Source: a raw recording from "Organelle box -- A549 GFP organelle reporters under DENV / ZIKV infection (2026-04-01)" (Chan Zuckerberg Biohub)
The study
Live A549 human lung adenocarcinoma cells, each well carrying one GFP-tagged organelle marker (SEC61B, TOMM20, EEA1 or CLTA), were imaged in 3D every 6 h on a spinning-disk confocal. Wells were uninfected or infected with Dengue or Zika virus.

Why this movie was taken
It is one of 16 TOMM20 fields from the two Zika wells (this one is well B5), part of a collection for comparing organelles and cell shape between conditions; it was not chosen for any event. Left panel: GFP-tagged TOMM20 (mitochondrial outer membrane), grey, a maximum projection that may not span the whole cell depth, gamma 0.7, brightest parts may saturate. Right panel: label-free phase of the same field, one plane. Scale 0.352 µm per pixel. Only 4 frames, at 0, 6, 12 and 18 h after the first; filming began a few hours after virus was added, exact delay and dose not given. No channel shows which cells are infected. Cells can move, divide or detach unseen between frames, and bleaching, drift and focus are uncorrected. Fields of one well may overlap and are not independent replicates.

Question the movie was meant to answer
Do the arrangement, shape or brightness of mitochondria, and the number and appearance of cells, change over 18 h in a Zika-infected well, and if so how?

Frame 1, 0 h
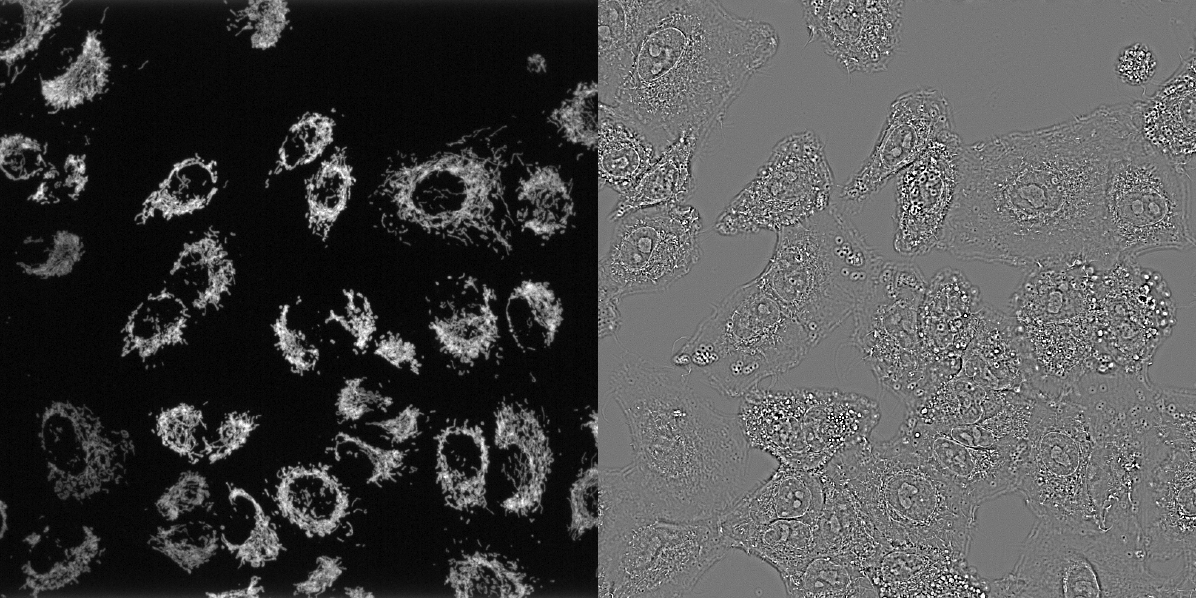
These A549 cells, a lung epithelial cancer line, carry GFP on TOMM20, an import receptor of the mitochondrial outer membrane, so the signal maps where mitochondria lie and how they are shaped. Fusion and fission set their length, while microtubule motors spread them outward or gather them near the nucleus. Zika replicates on ER membranes, which contact mitochondria, and mitochondria also carry MAVS, the adaptor for antiviral RNA sensing. In other work, flavivirus infection has been reported to elongate or fragment mitochondria depending on virus and cell type; the next 18 h test what happens here.

Most cells are still attached and spread, with nuclei and nucleoli clear in phase and open substrate between groups. Their mitochondria are mainly tubular and perinuclear: many cells ring the nucleus, others gather mitochondria into a one-sided cap, and one very large, flat cell sends long filaments outward. A few central cells hold shorter, clumped mitochondria. Several cells are packed with refractile granules or vacuoles, and one small, rounded, granular body with little TOMM20 signal is probably a dying cell or its remnant. With virus already present and no infection marker, this is an early, mixed state rather than an uninfected baseline. Differences in brightness between cells may partly reflect reporter expression or depth.

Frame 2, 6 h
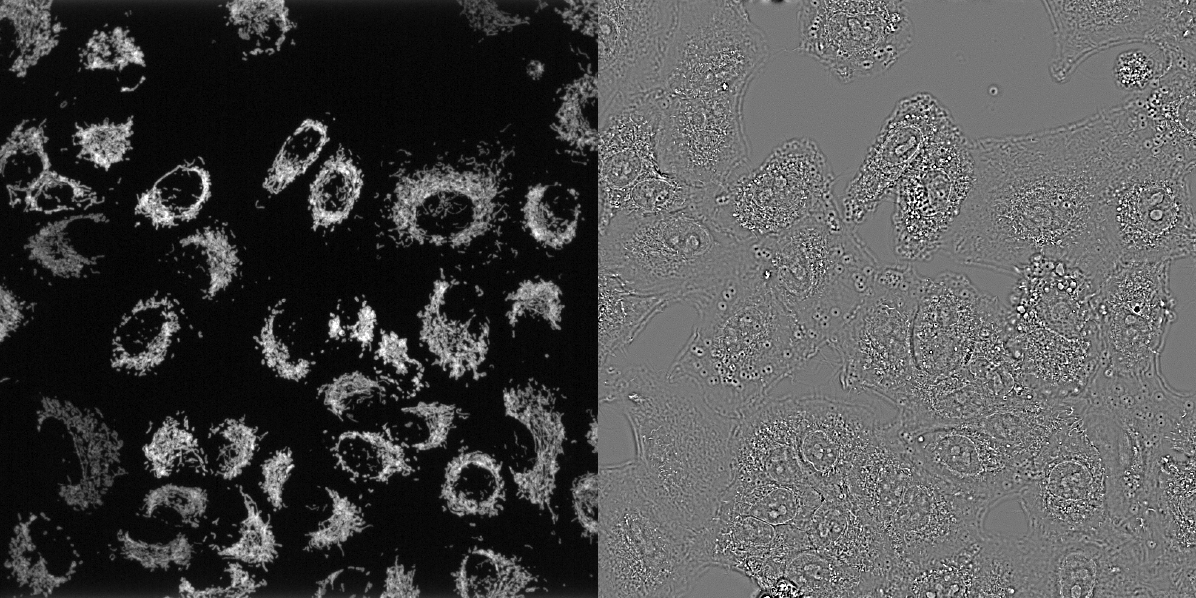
Mitochondria have become shorter in some cells but not others, so the population is diverging rather than shifting together. In the large flat cell, the long outlying filaments have given way to a denser perinuclear ring fringed by short, curved pieces. The clumped central cells now hold tighter, brighter knots with detached beads and short chains, and a neighbouring crescent looks more granular. Adjacent cells still carry long parallel tubules, which argues against blur alone. Probably fission (usually driven by DRP1) now outpaces fusion in the affected cells, with inward transport or loss of peripheral tracks adding to the clustering. Zika could cause this, but so could ordinary stress, and infection status is unknown.

The cells show no widespread loss: they remain attached, and several, including a granular group in the lower field, look flatter with fewer refractile vacuoles, though focus may contribute. One mid-field cell stays heavily vacuolated, and the small rounded body persists. Mitochondrial remodelling here is therefore not accompanied by general cell death.

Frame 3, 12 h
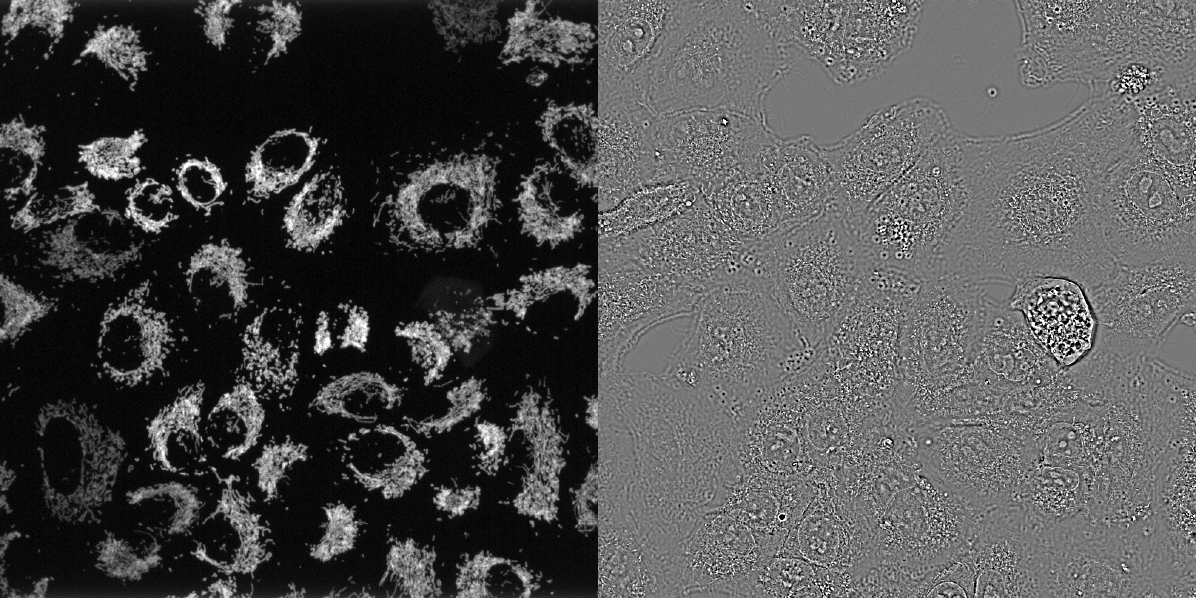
One cell is dying while its neighbours continue to spread and probably divide. The heavily vacuolated mid-field cell has shrunk into a dense, sharply bounded, coarsely granular body. A faint, diffuse GFP haze fills exactly this outline, and dim, broken mitochondria lie within it, where a brighter network lay at 6 h; some of these may belong to a neighbour beneath. Probably TOMM20-GFP or a cleaved fragment has entered the cytosol as the outer membrane failed, though autofluorescence could contribute. Apoptosis, necrosis and virus-induced vacuolar death cannot be separated here.

Elsewhere fates differ. The granular crescent has broken into scattered short pieces, now on both sides of its nucleus, consistent with continued fission, and the bright knots remain compact. The large flat cell keeps a few long tubules at its margin, but most outlying mitochondria are short and its ring stays dense, so the loss of its outer network has not clearly reversed. A single ringed cell to the left appears replaced by two smaller ringed cells, each around its own nucleus, probably daughters of an unseen division, and the granular pair beside it has flattened. Death remains isolated, and its link to Zika is unproven.

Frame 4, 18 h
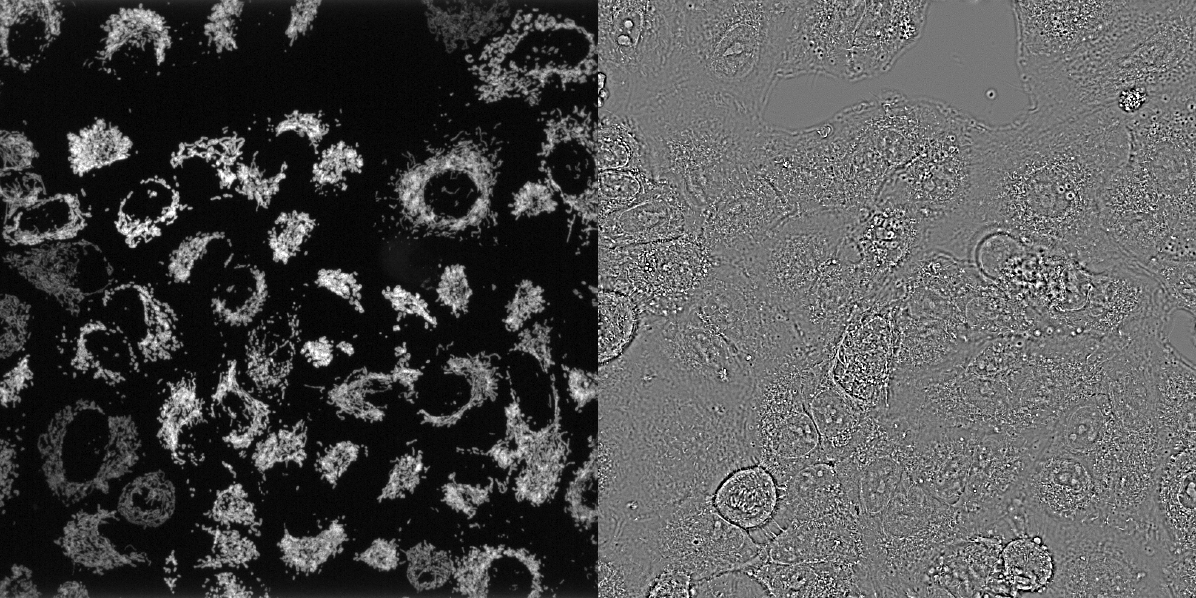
The dying cell is now breaking down. Its dense body has become ragged granular debris beside a ballooned, clear bleb. The diffuse GFP has gone from the debris but still fills the bleb, at roughly three quarters of the level in the cell body at 12 h. A signal that flows into a bleb free of granules is probably soluble GFP, and that bleb has not yet leaked its contents even though the rest of the cell has come apart. A compact, well-labelled mitochondrial tuft overlapping the debris probably belongs to a surviving neighbour beneath.

The cell whose crescent had fragmented has also changed: it is now densely granular and sharply outlined, with short, sparse, dimmer mitochondria. It may be retracting or starting to die, but it shows no diffuse haze, so its fate is open. At least three other cells have newly rounded, one trailing retraction fibres and one cut by the field edge, and all keep TOMM20 networks. They are probably entering mitosis, though early detachment is possible.

More cells now hold mitochondria as compact, one-sided perinuclear clusters. Crowding is a likely contributor, because an uninfected field of this set fills with similar clusters; inward transport or Zika-driven ER reorganisation could add to it. The large flat cell has drawn its network in further, leaving short peripheral pieces, while nearby crescents remain tubular.

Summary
Mitochondrial shape reflects fusion, fission and transport, and TOMM20 on the outer membrane reports the result. At 0 h most of these A549 cells carried tubular networks as perinuclear rings or caps, and many were granular or vacuolated. By 6 h networks had shortened in some cells, including the large flat cell, while neighbours stayed tubular. The flat cell kept a few long marginal tubules at 12 h, but its outer network shrank step by step to a tight ring with short pieces by 18 h. One vacuolated cell condensed by 12 h, filled with diffuse GFP haze, and was debris by 18 h with the haze confined to a clear bleb. A cell whose mitochondria fragmented by 12 h was densely granular and sharply outlined at 18 h, its fate unknown. The other cells spread and closed most open substrate, from about 20% of the field to about 4%. They probably divided: two small ringed cells replaced one at 12 h, and at least three cells had rounded by 18 h. By then, compact one-sided mitochondrial clusters were more common. Stress, crowding, the cell cycle or infection could each drive this remodelling.

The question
The movie answers this partly. Arrangement and shape change: mitochondria shorten in some cells from 6 h, and compact clusters become more common by 18 h, but tubular networks persist throughout. Total TOMM20 signal rises by about 40%, because mitochondria cover about 40% more of the field; their mean brightness stays within about 4%, although cells differ strongly from one another. Bleaching and incomplete depth limit finer comparison. Mitochondria-bearing cells become more numerous, probably through division plus migration into the field. Most flatten and crowd together, with one clear death (12–18 h) and one further suspect cell. Whether Zika causes any of this is not answered: infected cells are unmarked and virus was present before the first frame. An uninfected field of the same set also fills its gaps, gains mitochondrial area at steady brightness and acquires compact clusters, so none of these field-wide trends needs infection. Little cell loss is also compatible with infection, since in other work Zika-infected A549 layers began to decline only about 24 h after infection [PMC9431523] and apoptosis came late [PMC6912272].

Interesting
1. Refractile vacuoles become fewer between 0 and 12 h while cells spread; outside dying and rounded cells, bright points in phase fall by roughly a third and then return to about the starting number at 18 h. Recovery from plating or inoculation, lipid-droplet consumption or altered endolysosomes could explain the fall, but the return means that focus or cell height may explain much of it. The loss is clear in one lower granular group by 6 h. Lipid and lysosome dyes in mock and infected wells would test it.

2. Compact, one-sided clusters increase as the layer closes. Crowding may confine mitochondria, or viral ER reorganisation may displace them. The uninfected field, where similar clusters appear as gaps close, favours crowding, though one control field is not a density-matched test. Matched mock wells, then staining for viral envelope protein and double-stranded RNA, would separate these.

3. The dying cell's haze leaves the debris but persists in its bleb at 18 h. That suggests GFP, or a cleaved fragment, became soluble while at least part of the plasma membrane still held. Confidence is moderate for the location and low for the mechanism, because this is one cell and autofluorescence is possible. The fragmented cell that became dense by 18 h shows no haze, so it may be at an earlier stage or simply retracting. Imaging every few minutes with a caspase reporter, a membrane-impermeant DNA dye and an infection reporter would establish the order and any link to Zika.

